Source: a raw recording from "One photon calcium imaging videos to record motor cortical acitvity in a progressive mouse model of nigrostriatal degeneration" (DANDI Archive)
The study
MitoPark mice gradually lose nigrostriatal dopamine neurons and model progressive parkinsonism. The authors recorded primary motor cortex (M1) repeatedly at several ages in MitoPark and control mice during a reach-to-grasp task, to follow cortical activity and skilled movement as striatal dopamine declines.

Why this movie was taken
It is one of many recordings in that longitudinal collection, not chosen for its content. MitoPark mouse ncb2067, 20-week age point, freely moving; no reach times are given. Virally delivered CaMKII-GCaMP6f (brighter as calcium rises when a neuron fires) labels excitatory neurons in M1 contralateral to the dominant paw; the file lists layer 5 corticospinal cells. One-photon head-mounted microscope, side view through a prism lens. Left: fluorescence with out-of-focus glow; any vessels look dark. Right: same field, local dF/F minus its 25 px blur, zeroed at each pixel's 25th percentile, -0.5% black to +5.8% white; field-wide changes are removed, and vessel edges can show with motion or width changes. Recorded at 20 Hz, 7 raw frames averaged per frame (0.35 s); 171 frames, 0 to 59.45 s of a longer session. One blank raw frame was replaced. No motion or bleaching correction here; scale not recorded; orientation may be rotated or mirrored.

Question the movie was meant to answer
Which M1 neurons are active during the session, when, and how strongly, for comparison across ages and with controls?

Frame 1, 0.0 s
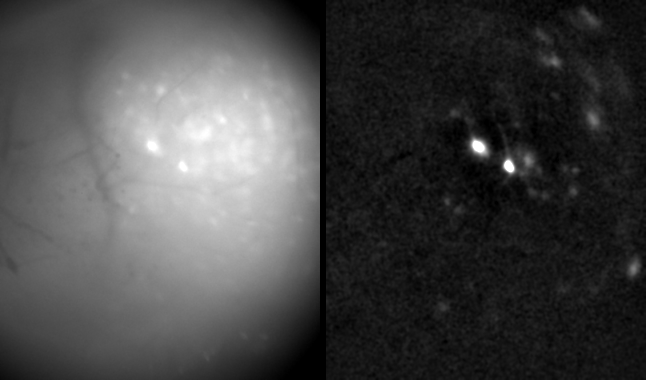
Excitatory neurons of primary motor cortex, probably including layer 5 cells that project to the spinal cord, are seen side-on in a freely moving MitoPark mouse. These pyramidal cells collect cortical and thalamic input on their dendrites and send commands toward brainstem and spinal circuits. When one fires, voltage-gated channels admit calcium, which GCaMP6f reports; its signal outlasts the spikes, typically by a second or so after a burst. At 20 weeks the loss of nigrostriatal dopamine should be well under way in this model, altering basal ganglia output to motor thalamus and hence cortical drive. The recording asks which cells fire, when and how strongly.

At the start, activity is sparse and uneven. Two neighbouring somata are far above their own baselines, saturating the dF/F display, so each has probably just fired a burst or is still firing. A thin process rising from one of them, likely its apical dendrite, carries signal too, as expected if spikes back-propagate or dendritic calcium channels open. A dimmer cell beside it and several scattered somata are modestly raised, some perhaps out of focus, while most of the labelled cluster stays near baseline. With no reach times, this firing cannot be tied to a movement.

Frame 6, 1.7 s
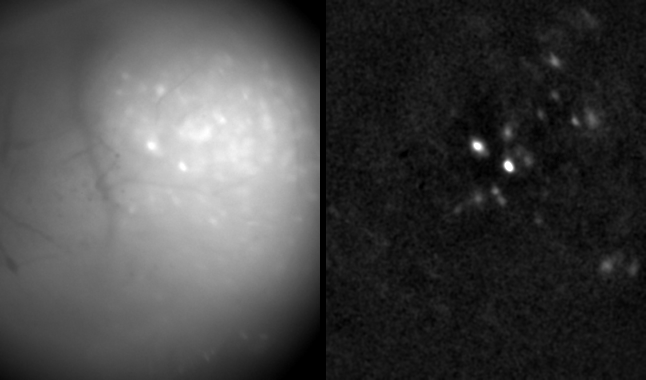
Activity is passing between small groups of neurons rather than sweeping the population. As the first cells decline, others switch on one after another within about 1.5 s: one below the bright pair and one above it by 0.7 s, the upper one already fading by 1.7 s; then another farther out by 1.0 s, and later one above the pair and one near the field's edge. Such staggered onsets suggest that each cell reaches threshold on its own mix of inputs, though common input with different delays would look similar.

Both bright somata still saturate the display, but their saturated cores have been shrinking within the first second, one faster than the other. Their calcium is therefore probably being cleared after bursts that ended at about the time the movie began. The dendrite loses roughly half its signal by 1.7 s while its soma stays bright. Thin dendrites usually extrude calcium faster because of their high surface-to-volume ratio, and a weaker dendritic signal also reaches background sooner.

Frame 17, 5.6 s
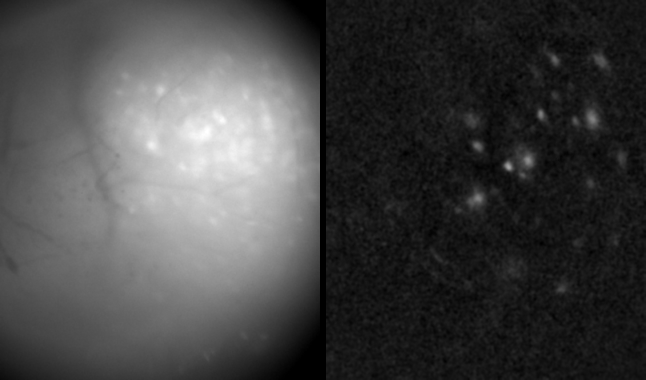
The two dominant neurons are winding down while activity passes to others. Both leave display saturation and fall to a modest level by 5.6 s, each close to a single exponential with a time constant of about 3.5 s. That shape fits firing that has largely stopped, with calcium then cleared at a steady rate. It is slow for GCaMP6f, whose half-decay averages about 0.35 s with viral expression in visual cortex (PMC4177405), so a large calcium load, buffering by the indicator or a tail of sparse spikes is probably prolonging it.

Few other cells are active around 3.1-3.5 s, apart from a small soma touching one of the pair, which switches on by 3.1 s and then fades. From about 4 s a second group is recruited: a broad, probably defocused soma rises and stays up, a sharper one with a faint process peaks near 4.9 s and is already falling, and the dim cell beside the pair and the cell below it are clearly raised by 5.6 s. Several of these were active in the first two seconds and then quieted, so the same cells are being re-engaged, perhaps by a renewed shared input. Whether that accompanies a movement cannot be told here.

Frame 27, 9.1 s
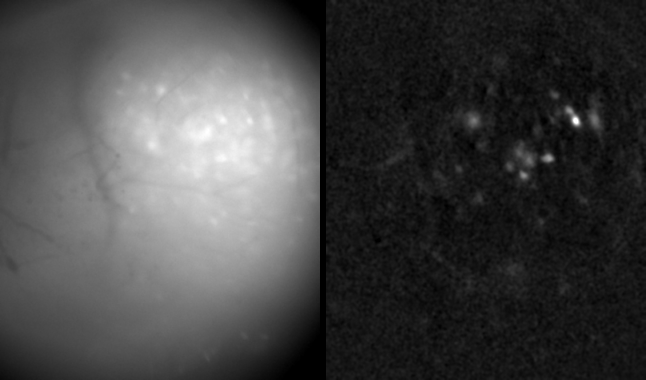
A new neuron now dominates with what looks like one strong burst. Only slightly raised at 5.6 s, it saturates the display by about 6.3 s and keeps climbing to a peak near 7.3 s, at least 1.7 times the display limit. It then falls smoothly, losing about a third by 9.1 s. It stays above the display limit for nearly 3 s, but a burst of 1-1.5 s followed by slow calcium clearance is enough to explain that; no renewed rise is seen. At 6.3-6.6 s, thin processes carry signal away from opposite ends of its soma, probably the apical dendrite and a basal dendrite. They begin to fade before the soma peaks.

Its neighbours fire more briefly and out of step. Two somata nearby peak around 7.3 s and fade, while another touching it rises by 9.1 s. The central cluster stays moderately active until 8.4 s and then weakens, as one cell beside it and one below it brighten. Earlier active cells farther out mostly quiet down, although one broad soma dips and recovers. Vessel edges appearing at 8.4 s suggest slight motion, making the faintest changes uncertain.

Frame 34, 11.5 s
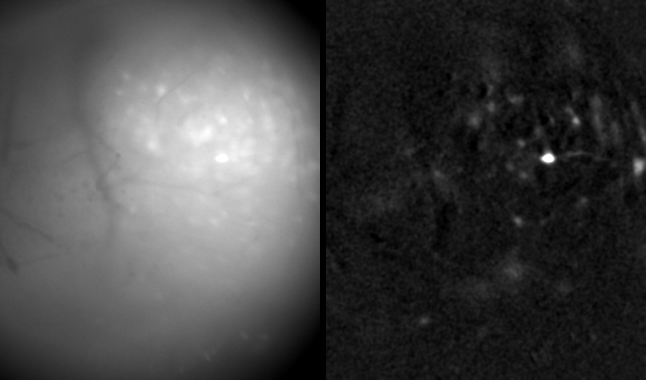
Activity has been handed over again: the neuron beside the central cluster, only moderately active at 9.1 s, rises in steps. It first saturates the display at 10.1 s, dips at 10.5 s and stays saturated from 10.8 s, bright enough to stand out in the raw fluorescence. The steps suggest successive bursts that add calcium faster than the cell clears it. A faint process rising above it brightens as well, probably its apical dendrite. A longer lateral process becomes clear only at 11.2-11.5 s and points back to this soma, but a cell at the field's edge, on its far side, switches on in the same frames, so either neuron could own it.

The previously dominant neuron leaves saturation and falls to a modest level, as expected if calcium is still being cleared after its burst. The cluster's cells fade out of step: its lower member is brightest near 9.4 s and its upper one near 10.1-10.5 s. A soma above them peaks briefly at 9.8 s. The edge cell is faintly raised from about 10 s and clearly from 11.2 s. Vessel-edge signals from 9.8 s point to motion, making the faint elongated signals unreliable.

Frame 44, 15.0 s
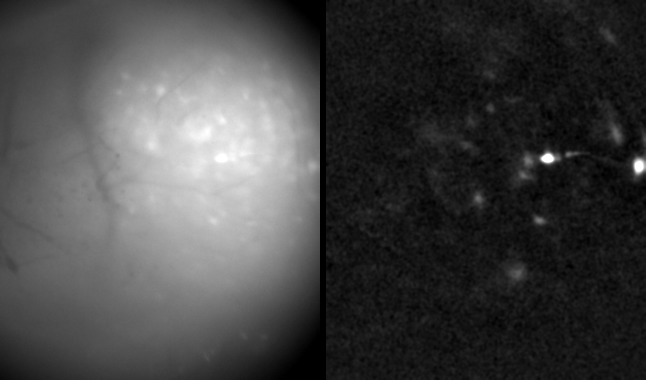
The neuron beside the central cluster fires in separate bursts while a second cell, at the field's edge, climbs to a high level. The first soma saturates the display for all 3.5 s, but its saturated core swells at 12.6 s, shrinks until 14.3 s and swells again at 15.0 s, so its spiking waxes and wanes. The lateral process does not follow it. The process weakens as this soma swells at 12.6-12.9 s, and brightens from 13.6 s while the soma shrinks. It follows the edge cell instead, which rises in two steps, to 11.9 s and again from 13.6 to 15.0 s. At 14.7-15.0 s the process can be traced to that cell. It is therefore probably the edge cell's process passing close to the first soma, although its brightest stretch lies nearest that soma; proximity does not show a connection.

Other cells respond briefly. The cluster's lower member peaks near 13.3 s and fades, a broad, probably defocused soma above follows a similar course, and the cluster cell nearest the dominant neuron rises by 14.3-15.0 s. Below, one soma is re-engaged and another switches on by 15.0 s. Motion signals weaken after 12.6 s, making these late changes more trustworthy.

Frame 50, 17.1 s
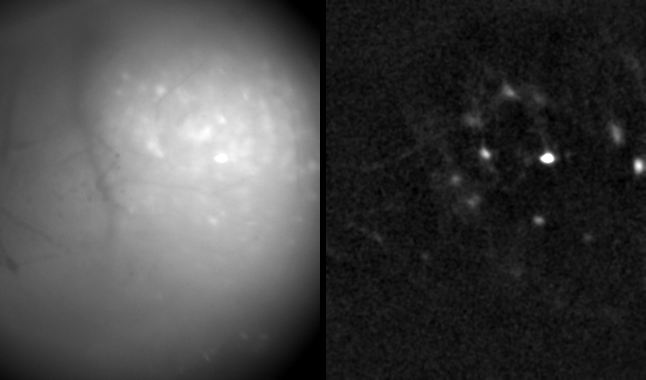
A new group of neurons is recruited almost together while the dominant neuron fires another burst. On the far side of the central cluster, several cells rise from about 16.4 s: one sharp soma becomes clearly bright by 16.8 s, with weaker, broader somata above and below it, and an upper cell brightens last. Onsets within about 0.7 s fit a shared input, but with this many active cells such a small group could also coincide by chance, and no behaviour can be assigned. The cluster fades meanwhile, so this is not a general rise.

The dominant soma stays saturated; its core shrinks to 16.1 s and then nearly doubles by 17.1 s. With that burst a faint process appears above the soma, probably its apical dendrite being loaded. The lateral process keeps fading through the same burst, losing its far stretch by 16.1 s and nearly all signal by 17.1 s, as the edge cell declines. This supports the edge cell as its owner. The elongated cell above the edge cell peaks near 16.1 s, and the lower soma near 16.4 s.

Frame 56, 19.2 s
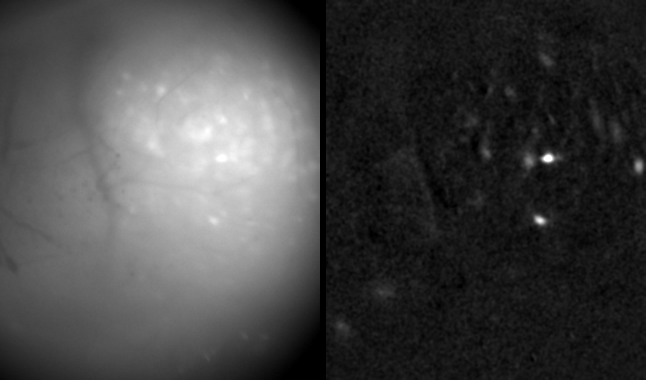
The group recruited near 16.4 s now falls quiet together, while single cells around the dominant neuron take up firing. The sharp soma drops to less than half its peak by 18.9 s and its broader neighbours fade to near background. A shared decline after near-simultaneous onsets fits a brief common input, though cells that stop firing will decline alike in any case as calcium is cleared.

The dominant soma stays saturated, but its core shrinks to less than half by 18.9 s and the process above it fades by 18.5 s, so its firing has probably eased. The cluster cell beside it rises from 17.5 s and persists. The lower soma, dim until 18.2 s, climbs and is brightest at 19.2 s, a second burst within about 3 s.

An upper soma peaks near 18.5 s and fades; the edge cell keeps declining slowly. Two diffuse patches appear far from the labelled cluster by 18.9 s, possibly defocused cells. Vessel edges at 19.2 s mark motion, so streaks among the upper cells are not reliable activity.

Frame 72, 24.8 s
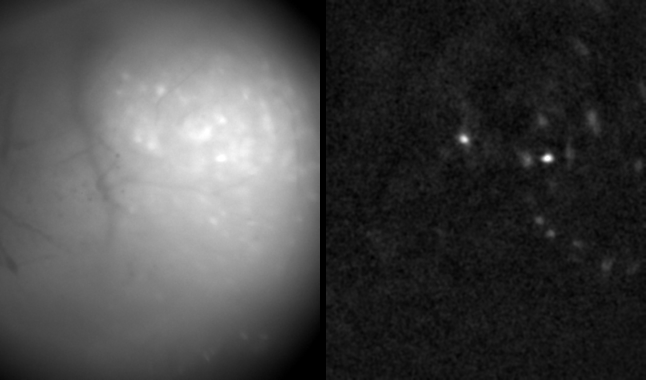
The dominant neuron goes on firing in repeated bursts while its neighbours respond in short turns. Its soma has saturated the display for 14 s, but the saturated core is not steady: it swells at 19.6 s, shrinks until 21.3 s and swells again at 22.0-22.4 s, when the process above the soma also brightens. These two bursts are about 2.5 s apart, the same gap as from the burst at 17.1 s. Calcium that clears over seconds bridges such gaps, so the long plateau reflects recurrent bursting rather than one uninterrupted discharge. By 24.8 s the core has shrunk strongly, as expected if clearance now outpaces entry.

Elsewhere, a tight group across from the lower soma peaks near 20.3 s and is mostly quiet by 22.0 s. The lower soma declines over about 5 s, while a small cell touching it is raised at 22.0 s, weak at 23.1 s and active again by 23.8 s. The edge cell nears baseline.

At 24.8 s a sharp soma on the far side of the cluster is strongly active after only a weak response near 22 s. It lies beyond the sharp soma recruited near 16.8 s, so it is a different neuron. Several dim spots are also raised in a row beyond the lower pair; they could be separate cells or parts of a process.

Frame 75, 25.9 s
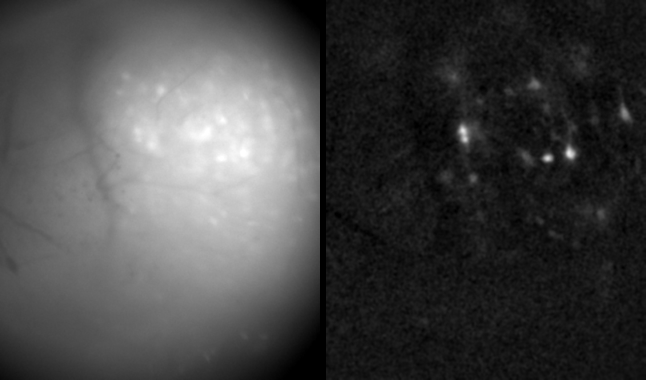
A new set of neurons is recruited within about 0.7 s as the long-dominant neuron finally winds down. That neuron's soma shrinks and falls below display saturation by 25.5 s, after about 15 s, so calcium extrusion is now outpacing entry and its spiking has probably slowed. Its neighbour on the side away from the cluster switches on by 25.2 s and is strongly active by 25.5 s, bright enough to stand out in raw fluorescence. A faint process above it may be its apical dendrite.

The sharp soma gains an active partner directly above it, which matches it by 25.9 s. Motion blur is an unlikely cause, because other somata are not doubled. A tapered cell near the field's edge and an upper soma rise last, while the row of dim spots fades.

Vessel-edge signals return during this recruitment, so the animal may be moving and sharing drive across these cells, but tissue motion alone cannot identify a reach and makes the faint upper streaks unreliable.

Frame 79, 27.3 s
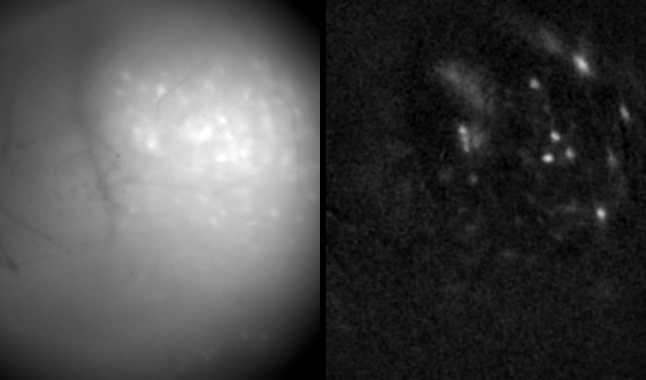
Activity shifts within the newly recruited set. The first cells fade while others build over about a second. The upper soma and the tapered edge cell peak around 26.2-26.6 s and weaken by 27.3 s. The dominant neuron's neighbour also falls steadily, and the process above it is lost first. This fits a short burst followed by clearance. The dominant neuron itself stops falling at 26.6 s and rises again by 27.3 s, so it has fired another, weaker burst.

Just above these two, a soma switches on at 26.6 s and is strong by 27.3 s. A thin process rising from it, possibly its apical dendrite, becomes visible from 26.9 s. A cell far below brightens over the same period. The elongated upper cell builds in every frame and sharpens, so it is probably truly active despite the earlier caution about motion.

The sharp pair dims as a third spot appears below it, and a broad glow spreads above, perhaps from defocused cells or dendrites. Such staggered responses could come from shared drive reaching cells at different times or from independent firing.

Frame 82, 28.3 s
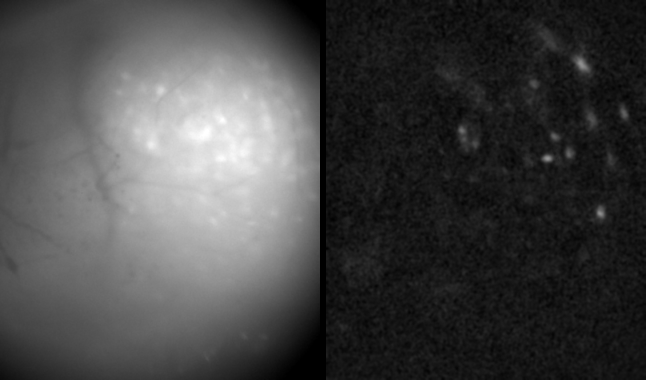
The recruited set is now mostly quieting together, as calcium is cleared after the burst of shared activity. The soma above the long-dominant neuron falls from strong to modest by 28.3 s, and its thin process fades into background before it does, again the dendrite-first pattern. The dominant neuron, its neighbour and the cell far below dim more slowly, so some spiking may continue in them.

The broad glow above the sharp group drops most by 28.0 s, while the elongated upper cell stays bright. Somata keep their place and sharpness, so a focus shift is an unlikely main cause; out-of-focus cells or dendrites probably stopped being driven. Within the sharp group, a neighbouring spot brightens at 27.6 s before all fade to a ring of spots. The ring is much wider than other somata, so it is probably several adjacent cells rather than one.

Against this decline, an elongated cell below the upper one appears faintly at 28.0 s and clearly at 28.3 s, so recruitment has not stopped.

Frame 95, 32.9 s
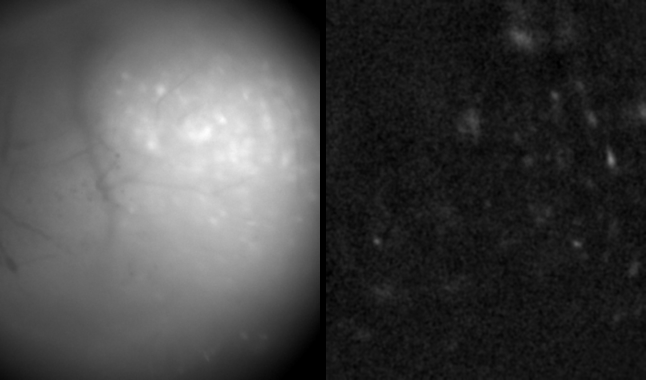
The neurons that had dominated fall quiet, and firing passes to weaker, mostly brief responses in other cells. The long-dominant neuron dims steadily and is near background by about 32 s, so its spiking has probably stopped or become too sparse to see, some 20 s after it first saturated the display. The soma beside it, toward the central cluster, rises by 29.0 s, peaks near 29.7 s and fades, while the elongated upper cell also winds down. Two small cells below follow briefly, then a lower soma peaks near 30.8 s.

The ring's spots take turns: one side brightens at 29.7 s and another at 31.5 s, with a thin process rising from it. Such independent responses support several adjacent cells rather than one.

A second tapered cell near the edge, below the one active at 26.2-26.6 s and faintly raised at 28.3 s, switches on by 31.5 s, peaks near 32 s and remains the brightest soma. The first tapered cell does not respond again. The taper probably marks the base of an apical dendrite. A broad upper patch, brightest at 32.9 s, could be defocused activity or motion.

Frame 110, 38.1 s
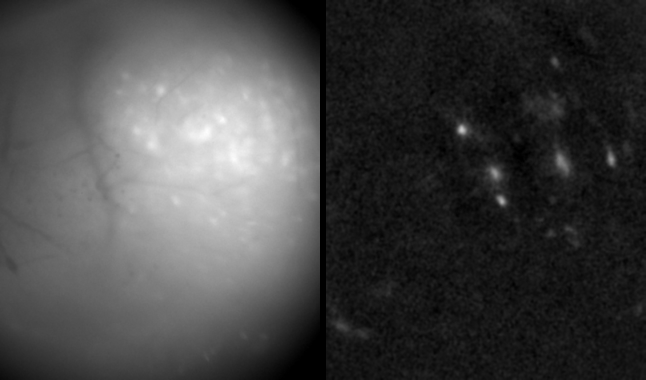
Firing is handed from the second tapered edge neuron to a new group nearer the middle of the labelled population. The edge cell falls until 33.9 s, builds from 34.3 s and peaks at 35.3-35.7 s, when a thin process extends from its narrow end. This supports the earlier reading of the taper as the base of an apical dendrite. The process weakens by 37.1 s and is lost by 38.1 s while the soma is still visible, repeating the dendrite-first fade. Two other somata respond only briefly, around 33.6 s, and an elongated upper cell peaks near 35.3 s and fades.

From about 36.8 s, two adjacent somata and a larger one on the edge cell's side switch on, clear by 37.1 s; the sharper of the adjacent two peaks at 37.4 s and is already fading at 38.1 s. A sharp soma within the former ring joins by 38.1 s. Two of these cells stand out in raw fluorescence, so they are not display artefacts. Their close but unequal onsets could reflect shared input reaching cells at different strengths, or chance. The diffuse glow above the larger soma could be its dendrites or defocused cells.

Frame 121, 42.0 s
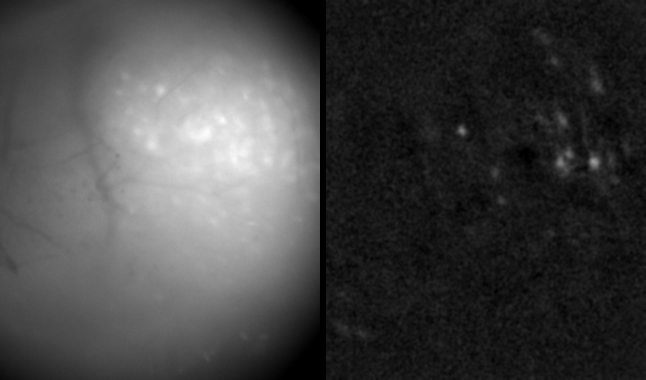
Activity moves away from the first members of this group as a tight knot of cells beside them takes over. The two adjacent somata decline steadily, as expected when calcium is cleared after firing stops, and the tapered edge cell nears baseline. The sharp soma dips at 39.5 s, then brightens to a second peak at 40.2 s, so it probably fired another burst.

What I called one larger soma is probably several neurons: a distinct soma emerges against its upper side from 39.9 s, becomes the brightest by 40.6 s, and the knot breaks into separate spots as it fades. A faint process above that soma at 40.6 s may be its apical dendrite. The diffuse glow weakens, then returns briefly at 40.6 s, so its source is probably re-engaged too.

Two lower somata rise and fall together, peaking near 39.9 s, consistent with shared input. At 42.0 s a soma between the knot and edge cell is newly bright; the unmoved sharp soma argues against displacement. Vessel-edge streaks make the fainter upper responses uncertain.

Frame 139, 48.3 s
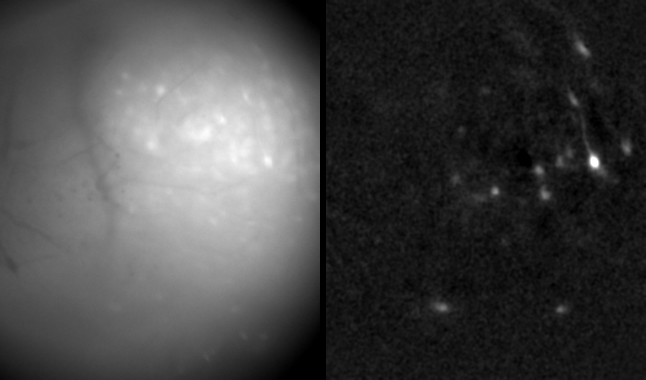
The neuron that switched on by 42.0 s fires two separate bursts, with onsets about 6 s apart (41.6 and 47.6 s). It peaks near 43.0 s, saturating the display, falls to modest by 46.2-47.2 s, then saturates again at 48.3 s, already higher than at the first peak. A long thin process, probably its apical dendrite, is prominent in both bursts and indistinct between them, so dendritic calcium follows the strong firing, as back-propagating spikes or dendritic channels would produce. An elongated spot along its far stretch is raised from 47.2 s and is already falling by 48.3 s while the process still brightens, so it is probably another cell.

The sharp soma peaks with the first burst, at least its third, then fades over about 4 s. The knot's upper soma peaks later, near 43.8 s, with its own process. Neither joins the second burst, so the cells are not locked into a fixed group.

New recruitment is scattered: a soma below peaks near 45.1 s, two isolated cells far below follow in turn from about 46 s, and small somata near the old cluster brighten by 48.3 s.

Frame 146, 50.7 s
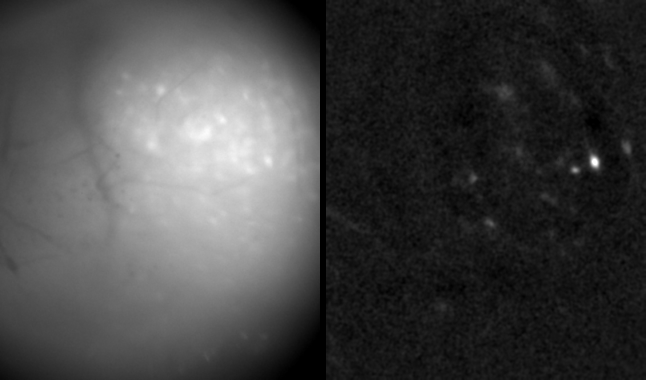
The second burst of the dominant neuron is ending, and its dendrite again clears first. Soma and probable apical dendrite peak together near 49.0 s, with the soma well above its first burst. The dendrite then falls to half in about 1.05 s, keeps mainly its stretch near the soma by 49.7 s and is almost lost by 50.7 s, whereas the soma is still at about 60% of its peak at 50.7 s. Relative to its own peak the dendrite therefore clears faster; it is not only a weaker signal reaching background sooner. The soma still saturates the display but its core is smaller, so spiking has probably eased while calcium is being extruded. The elongated spot farther along the process remains faintly visible after the stretch between has gone, which favours a separate cell, though not conclusively.

Around it, responses are brief and staggered. Two small somata on its cluster side fade together after about 48.6 s, a cell on the field-edge side peaks near 49.0 s, and a small soma touching the dominant cell's side switches on by 49.7 s and holds. Near the old cluster, one cell is raised at 49.0 s, its neighbour peaks at 50.0 s, and a lower soma follows by 50.4-50.7 s. The two far cells go quiet. A vessel-edge streak from 49.7 s makes the diffuse upper patches uncertain.

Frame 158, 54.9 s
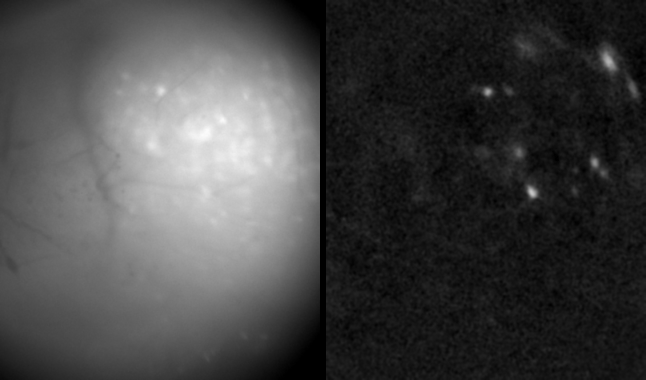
Firing passes from the dominant neuron to an upper pair of cells and then to scattered others. The small soma on the dominant cell's cluster side fires again, peaking at 51.4-51.8 s and fading by 54.2 s. The dominant soma declines with no visible apical dendrite, but its fall halts at 52.1-53.2 s and then resumes. A few further spikes, too few to load the dendrite visibly, would explain the pause. A cell touching its far side appears by 52.8 s.

An upper soma builds from 51.4 s and saturates the display at 52.8-53.5 s. Its neighbour rises by 52.8 s and both decline together, consistent with shared input. A sideways process beside the brighter soma, perhaps a basal dendrite or adjacent cell, fades with it.

From 53.5 s recruitment shifts: an elongated cell at the field's edge rises, then another above it builds to strong by 54.9 s, when a lower soma, weak at 53.5 s, brightens sharply. Vessel-edge streaks are now weak, and somata hold their places, favouring real activity over motion.

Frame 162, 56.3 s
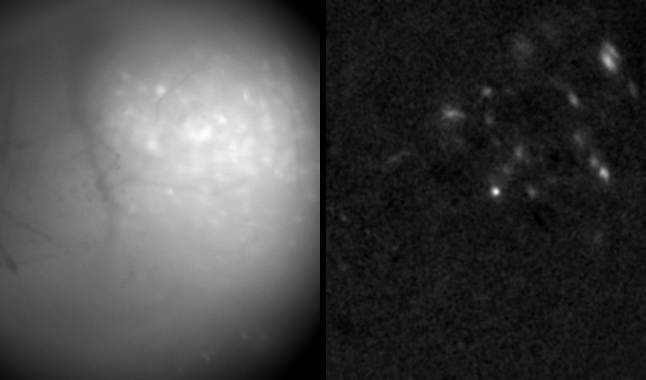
Firing is handed over between near neighbours, one cell's calcium clearing as the next one's climbs. The lower soma that brightened at 54.9 s fades steadily, while a small soma beside it, barely detectable at 55.3 s, rises close to display saturation by 56.3 s and stands out in raw fluorescence. A faint patchy trail toward the central cluster appears from 56.0 s, possibly its dendrite or a row of weakly active cells. On the field-edge side, one member of an adjacent pair dims slightly as its partner becomes strong, and a broader soma above them joins weakly. These opposite changes within pairs argue against shared motion or a general rise.

The upper edge cell stays strongly active, and a parallel streak separates beside it from 55.6 s, probably a second cell or a process, while the elongated cell below it fades. By 56.3 s a broad soma near the dimming upper pair and a sharp elongated cell are newly recruited. Faint vessel-edge streaks return, so the weakest signals remain uncertain.

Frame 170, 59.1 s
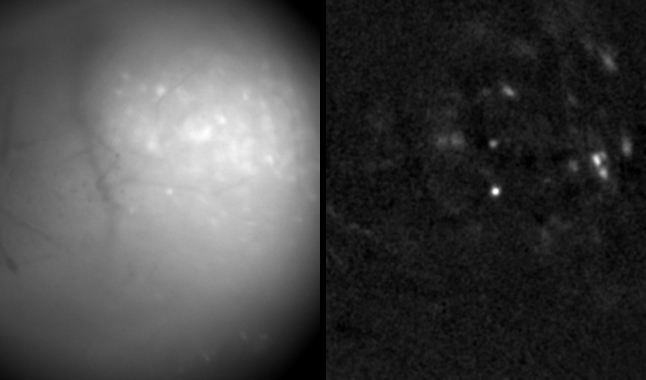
The small lower soma fires a second, stronger burst within about 2 s of its first. Its calcium falls to 57.0 s, turns up at 57.4 s, saturates the display from 57.7 s and peaks near 58.4 s. The near stretch of the patchy trail toward the central cluster lingers to 57.7 s but does not brighten with this burst, while a short process on the soma's other side does, peaking at 58.1 s. The trail was therefore more likely a row of weakly active cells than this neuron's dendrite. The new process, probably its real dendrite, leaves the soma in the same direction as the apical processes of other cells and is nearly lost by 59.1 s while the soma stays bright.

On the field-edge side the lower member of the pair peaks near 57.4 s, then a soma overlapping the upper member's place brightens and overtakes it by 58.8 s. Its centre is displaced from that of the upper member while the lower one stays put, so it is probably another neuron, newly recruited. A third spot beside them at 59.1 s is probably a further neighbour. The upper edge cell declines steadily.

Elsewhere, diffuse activity passes between adjacent defocused sources, one soma holds from 57.7 s, and the weaker member of the earlier upper pair fires again, peaking near 58.8 s, this time without its brighter partner. Recruitment remains staggered to the end.

